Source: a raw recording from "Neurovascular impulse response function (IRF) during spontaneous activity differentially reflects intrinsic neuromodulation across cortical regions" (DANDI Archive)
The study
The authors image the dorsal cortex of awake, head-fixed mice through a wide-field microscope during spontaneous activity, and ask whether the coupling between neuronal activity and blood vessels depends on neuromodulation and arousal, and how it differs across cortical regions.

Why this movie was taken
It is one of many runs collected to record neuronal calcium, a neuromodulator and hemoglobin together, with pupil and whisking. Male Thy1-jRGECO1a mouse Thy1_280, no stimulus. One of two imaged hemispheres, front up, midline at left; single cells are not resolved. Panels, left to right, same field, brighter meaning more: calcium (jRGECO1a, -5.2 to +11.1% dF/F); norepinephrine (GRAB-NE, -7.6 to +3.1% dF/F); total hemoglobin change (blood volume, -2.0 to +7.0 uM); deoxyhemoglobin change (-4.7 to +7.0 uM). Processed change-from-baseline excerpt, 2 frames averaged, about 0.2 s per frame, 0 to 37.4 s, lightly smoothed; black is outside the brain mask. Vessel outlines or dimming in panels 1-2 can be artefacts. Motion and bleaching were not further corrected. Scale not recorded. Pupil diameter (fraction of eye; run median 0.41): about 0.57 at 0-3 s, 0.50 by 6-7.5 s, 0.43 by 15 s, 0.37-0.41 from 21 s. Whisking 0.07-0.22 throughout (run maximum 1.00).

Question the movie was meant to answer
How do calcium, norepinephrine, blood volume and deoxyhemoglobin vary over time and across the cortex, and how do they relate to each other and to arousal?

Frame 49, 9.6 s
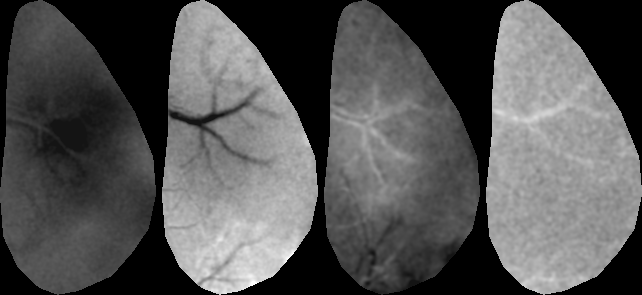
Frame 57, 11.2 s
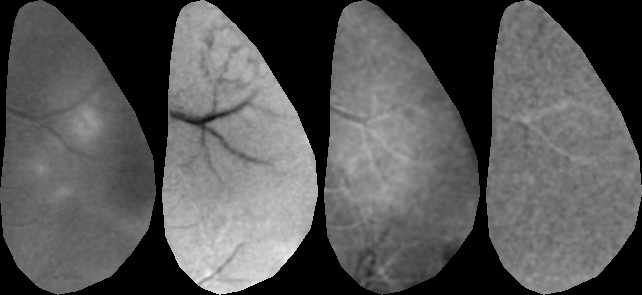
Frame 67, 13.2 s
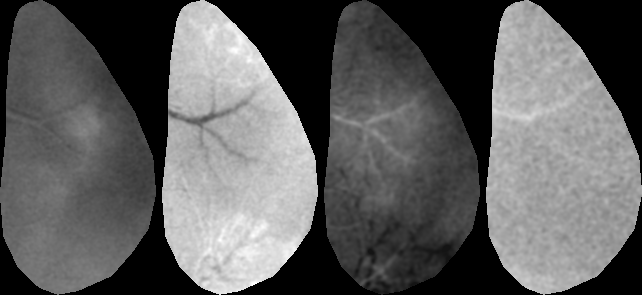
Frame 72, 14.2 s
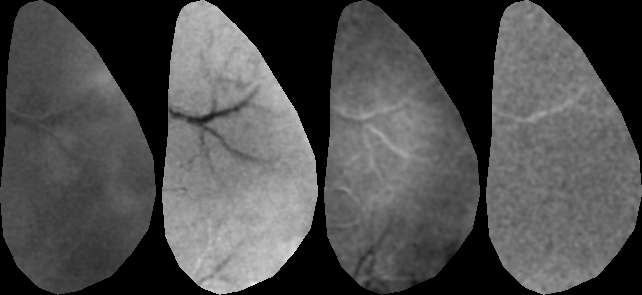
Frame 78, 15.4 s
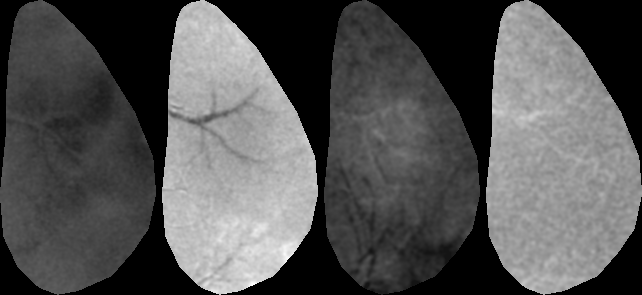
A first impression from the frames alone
Nearly uniform oxygenation swings every 2-4 s, larger in deoxyhemoglobin than in blood volume. Tissue deoxyhemoglobin rises and falls together across the field (94% shared variance after 9 s, from the summary), with uniformly high frames at 22.4, 27.6, 30.8 and 33.0 s and low ones at 11.6, 25.6 and 28.8 s. Roughly 0.3 Hz is faster than classical 0.1 Hz vasomotion, and the small blood-volume change suggests that flow or arterial saturation varies more than vessel size. Irregular breathing, blood-pressure waves or synchronous neuronal up and down periods could each pace it. Swings persist at a small pupil, so high arousal is not needed.

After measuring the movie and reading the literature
Brain oxygenation swings often follow small whisker movements
In all six recordings the whole imaged brain surface became more and less oxygenated together every few seconds, and in four of the five recordings with a whisker trace (three of four mice) oxygenation rose just under a second after small whisker movements, although what links movement to the blood was not tested.

The swings are real, and they occur in 6 of 6 movies from four mice. In the main movie after 9 s one component carries 92% of raw deoxyhemoglobin (HbR) variance, and in 0.1-1 Hz each of 36 tissue blocks follows the global trace (median R2 0.99). Peaks come every 1.8-4.0 s, median 3.0, and the unfiltered trace agrees. HbR varies 2.3 times as much as total hemoglobin (HbT), 1.5-3.3 times across movies. The rhythm is irregular, and 'uniform' describes timing rather than size: veins swing 1.5 times tissue.

The reader left the pacemaker open. The supplied whisking trace accounts for much of it in 4 of 5 movies that have one. Whisking energy precedes a fall in HbR by about 0.75 s (r = -0.73 to -0.82; p = 0.005 each against whisking borrowed from other movies). Movie 036 is a real exception (r = -0.39, p = 0.23): it has the swings, and coarser bins do not explain the failure, because the other four keep r = -0.73 to -0.86 when rebinned equally. So whisking cannot be the only source.

HbT rises before HbR falls, by 0.33-0.54 s, in all six movies. I infer dilation or flow washing out deoxyhemoglobin after small fidgets. Causation and mechanism are untested: nothing was manipulated, and respiration, pressure and flow were not recorded.

Calcium contributes: it predicts held-out HbR with r = 0.44-0.65 in all five movies tested. After a lagged regional calcium model, whisking still predicts HbR in three positive movies (-0.67 to -0.70) but only weakly in 993 (-0.33). Breathing and sniffing are the strongest alternatives for the remainder, since respiration is reported to alter cortical oxygen at rest (PMC6893036).

Could processing have made this? Spatial smoothing raises shared variance slightly (92 to 96%). Averaging two 10 Hz frames cannot remove an aliased heartbeat, but larger venous HbR swings argue against one. Assumed optical pathlengths could inflate the HbR/HbT ratio, so 'flow more than volume' stays unproven. Clips of 37-56 s, mostly chosen where pupil varies, give 25 whisking bins each and may over-represent movement; whole runs are needed. Motion is weak in the main movie but correlates up to 0.58 with HbR in 993.

The reader was right that high arousal is not needed, though small movements continue at small pupil. The source paper could not be opened; its abstract does not mention the swings. The nearest paper, PMC8802326, already says fidgeting drives much of spontaneous hemodynamics. What is left as new is the HbR-dominated size, spacing and lag.

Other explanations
1) Breathing or sniffing altering arterial saturation: 35% as contributor, 15% as main source. For: PMC6893036 reports respiration rate correlating with cortical oxygen at rest after a slight delay; whisking still predicts HbR after a lagged calcium model in 3 of 4 positive movies. Against as sole source: HbT leads in 6 of 6, and saturation alone would not move HbT (inference). The artery test is uninformative: arterial pixels swing 1.03-1.13x against 1.00-1.06x nearby tissue, at about zero lag. Not recorded. 2) Thy1 neuronal up/down periods driving flow: 15% as main, likely a contributor. For: calcium alone predicts held-out HbR, r=0.44-0.65 in 5 of 5; calcium precedes the HbR fall in main (r=-0.72 at 0.73 s, p=0.007); in 036 calcium relates to HbR (partial r -0.80) where whisking does not; in 993 the whisking link drops to -0.33 after regional calcium. Against: lag scan not significant in 010 and 028, p=0.053 in 993, near-zero or negative lag in 022 and 036. 3) Blood-pressure waves or intrinsic vasomotion: 10%; nothing measured excludes a contribution, and it is live for 036. 4) Illumination, motion or aliased heartbeat (frames at 10 Hz): 3%. Veins exceed tissue 1.45-1.63x and HbT leads with a lag, unlike a uniform light error; a cardiac alias should favour arterial volume (inference). Motion terms reach 0.58 in 993 and 0.53 in 022. 5) Pathlength calibration: not a source of swings, but a live doubt about the HbR/HbT ratio, since X525 and X625 are assumed constants.

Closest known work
Nearest: PMC8802326 (opened), a review stating that whisking and body motion drive much of the spontaneous hemodynamic signal, that re-analysed 'vasomotion' has a large movement component, and that breathing changes oxygenation too. Same explanation; the passages read do not describe field-wide HbR swings every few seconds. PMC7758068 (opened): whisks of 0.5-2 s raise HbT by 2.5 uM, more for longer bouts; whisking events said to occur every 10-15 s. Same trigger; differs in reporting HbT and slower spacing. PMC6893036 (opened): respiration rate correlates with cortical oxygen at rest; with locomotion oxygenation rises even when dilation is blocked. Breathing was measured there, not here. PMC10592480 (opened): Thy1-jRGECO1a mice, HbT and HbO up and HbR down with movement; analyses HbT low-passed at 0.25 Hz, which would reduce swings near 0.3 Hz. PMC11177117 (opened): the imaging system; no analysis of these swings in the passages read. LEFT AS NEW: only the HbR-dominated size, the few-second spacing and the 0.75 s whisking lag, in 4 movies from 3 mice.

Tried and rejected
Coarse bins as the reason 036 fails: rejected by rebinning. Image motion: weak in main, but up to 0.58 (993) and 0.53 (022) against HbR, so not excluded there as a companion; image-shift change against whisking -0.17 to 0.29. Filter ringing: rejected, unfiltered peaks agree in main; in the others the unfiltered medians differ from the filtered ones (for example 3.1 against 5.0 s in 993), so their period is not well defined. NE as driver: NE leads HbR by 0.32 s (r=0.84) in main but mirrors HbT at about zero lag in 5 of 5 NE movies (r -0.77 to -0.94) with vessel-shaped gain maps, so residual blood absorption cannot be told from vasoconstriction; not used as evidence. Tissue-to-vein lag (0.01-0.08 s) and the artery test do not separate flow from saturation. The whisking-to-HbT link is weaker and less consistent in lag (022 peaks at -0.25 s, 036 r=0.29). First permutation test ignored autocorrelation; replaced by mismatched-movie surrogates. Slow-versus-fast HbR/HbT ratio: no consistent pattern (below 0.1 Hz, 0.99-3.44).

